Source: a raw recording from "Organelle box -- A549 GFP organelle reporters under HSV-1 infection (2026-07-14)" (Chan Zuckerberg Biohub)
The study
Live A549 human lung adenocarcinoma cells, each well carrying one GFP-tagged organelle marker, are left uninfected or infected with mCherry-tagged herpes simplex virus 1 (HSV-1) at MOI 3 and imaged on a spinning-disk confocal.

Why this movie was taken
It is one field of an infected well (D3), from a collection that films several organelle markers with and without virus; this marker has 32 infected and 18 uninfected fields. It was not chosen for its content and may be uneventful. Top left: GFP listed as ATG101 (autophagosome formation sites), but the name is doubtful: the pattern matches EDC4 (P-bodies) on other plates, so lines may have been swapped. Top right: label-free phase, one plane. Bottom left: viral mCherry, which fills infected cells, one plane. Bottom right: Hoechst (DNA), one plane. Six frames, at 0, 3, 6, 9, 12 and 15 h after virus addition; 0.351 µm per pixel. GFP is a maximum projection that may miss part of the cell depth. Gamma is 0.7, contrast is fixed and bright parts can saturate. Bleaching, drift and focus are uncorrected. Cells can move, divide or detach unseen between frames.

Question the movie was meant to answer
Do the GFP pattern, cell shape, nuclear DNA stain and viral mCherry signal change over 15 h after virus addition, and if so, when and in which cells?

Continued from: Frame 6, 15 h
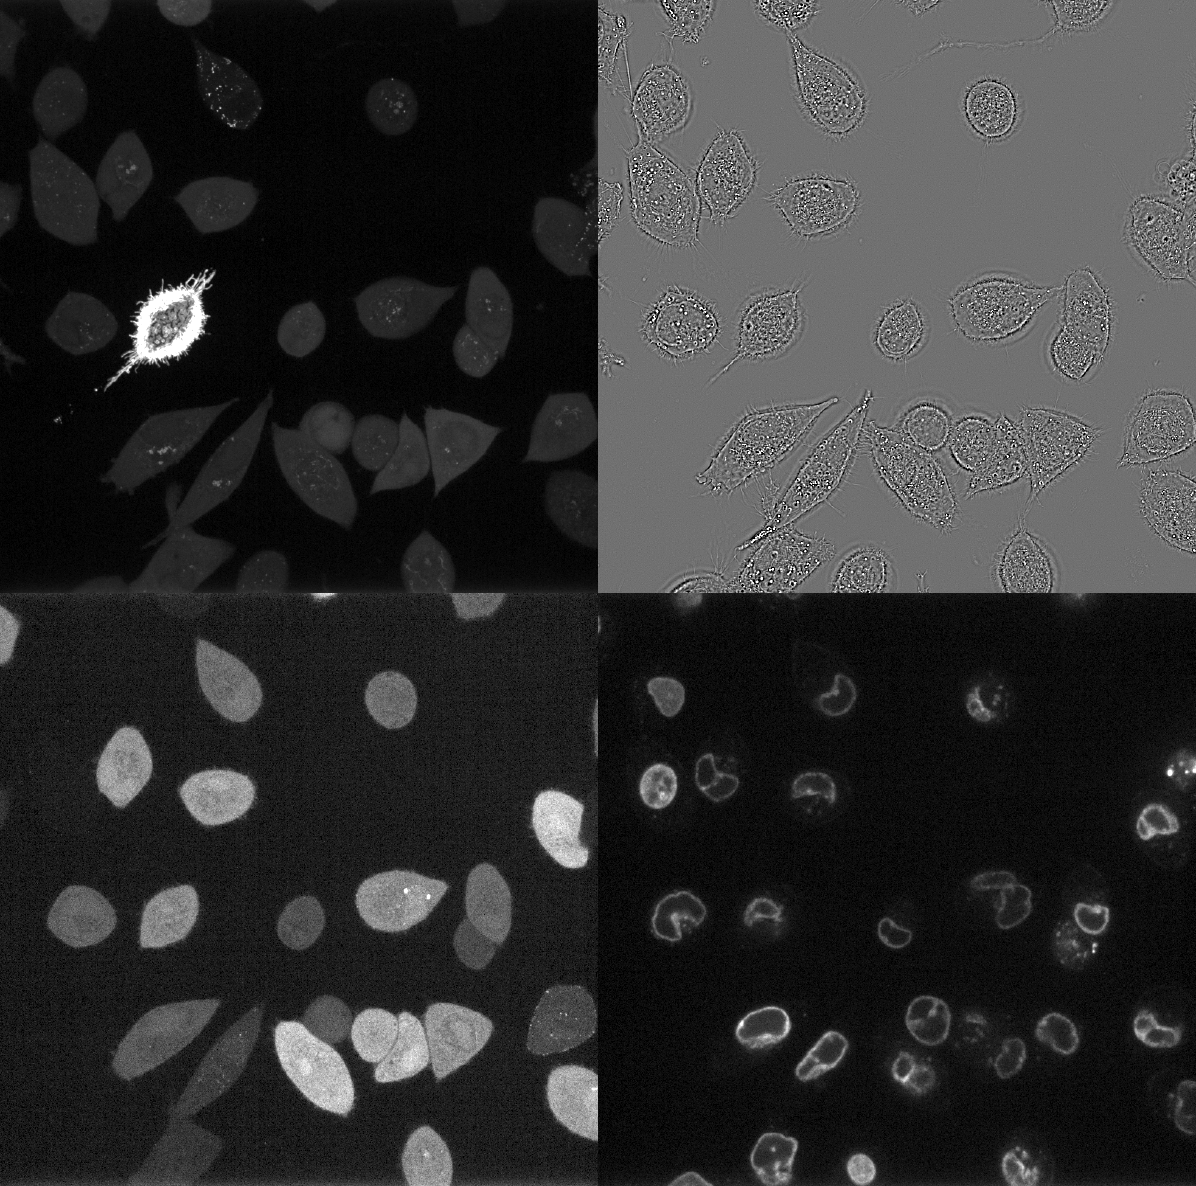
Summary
HSV-1 delivers its genome to the nucleus, expresses its genes and replicates there, and here it does so out of step from cell to cell. At 0 h the A549 cells were spread or spindle-shaped, with textured nuclei and no mCherry. By 3 h many had shortened or rounded before the reporter was clearly on. At 6 h about ten cells made faint mCherry, and several had host DNA withdrawn to a thin rim, as expected if replication compartments fill the nucleus. By 9 h about twenty were positive, and rims and crescents were common. From 9 to 12 h early and late cells gained similar amounts of mCherry; by 15 h at least two of the earliest had levelled off while late starters and island cells still brightened. Rounding was not a one-way path: several cells lengthened again while infected. Two island cells probably fused between 6 and 9 h. GFP puncta changed in size and number but were not broadly lost. At 15 h most cells remained attached, a few were still mCherry-negative, and there was no widespread lysis.

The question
Largely answered for mCherry, DNA and shape; not for GFP. mCherry is clear from 6 h and marks about 80% of nuclei in the field by 12-15 h. Hollow nuclei appear at 6 h and make up more than half by 12-15 h, mostly in mCherry-positive cells or cells that soon become positive; uninfected nuclei stay filled. Cells draw in from 3 h, and their cover falls from 45% to 23% of the field, while uninfected cells spread, divide and reach 76-86% by 15 h. Retraction is therefore linked to infection, though it began later in another infected well and its cause is untested. GFP puncta drop between 0 and 3 h in infected and uninfected fields alike, so that drop is not viral. Later they become more conspicuous in several infected cells without a consistent relation to mCherry. Diffuse GFP falls by about 40% in infected fields and little in uninfected ones, but also in cells without mCherry; host shutoff, bleaching or early infection could contribute. The movie cannot identify the marker, and 3 h gaps limit the ordering of events.

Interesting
1. Chromatin can hollow before the reporter is strong, but the order varies. The lower-left spread cell had a hollow nucleus at 12 h with faint mCherry and clear mCherry at 15 h; the upper round island cell was already faintly positive at 12 h with a largely textured nucleus that opened large voids by 15 h. Nuclear shape may detect some infections earlier. Moderately sure, from few cells; test with ICP8 staining and faster imaging.

2. Infected cells respread along former paths. The overexpressing cell rounded at 3 h, leaving retraction fibres, then reoccupied its old axis; the large-puncta cell extended again toward its former apex. Residual adhesions may guide recovery. Sure of the respreading, less of the cause; test with paxillin imaging.

3. Touching cells can stay separate or apparently merge. In one right-hand pair the upper cell was faintly positive at 6 h and its lower neighbour only at 12 h, with a sharp step in mCherry between them. In the island, a positive round cell and its negative neighbour at 6 h became one evenly labelled body by 9 h, with one hollow and one filled nucleus; the second hollowed by 12 h. Shared cytoplasm may have carried infection to the second nucleus, but it could already have been infected. Fairly sure of a single body, unsure of the cause; test with a membrane marker and minute-scale imaging.

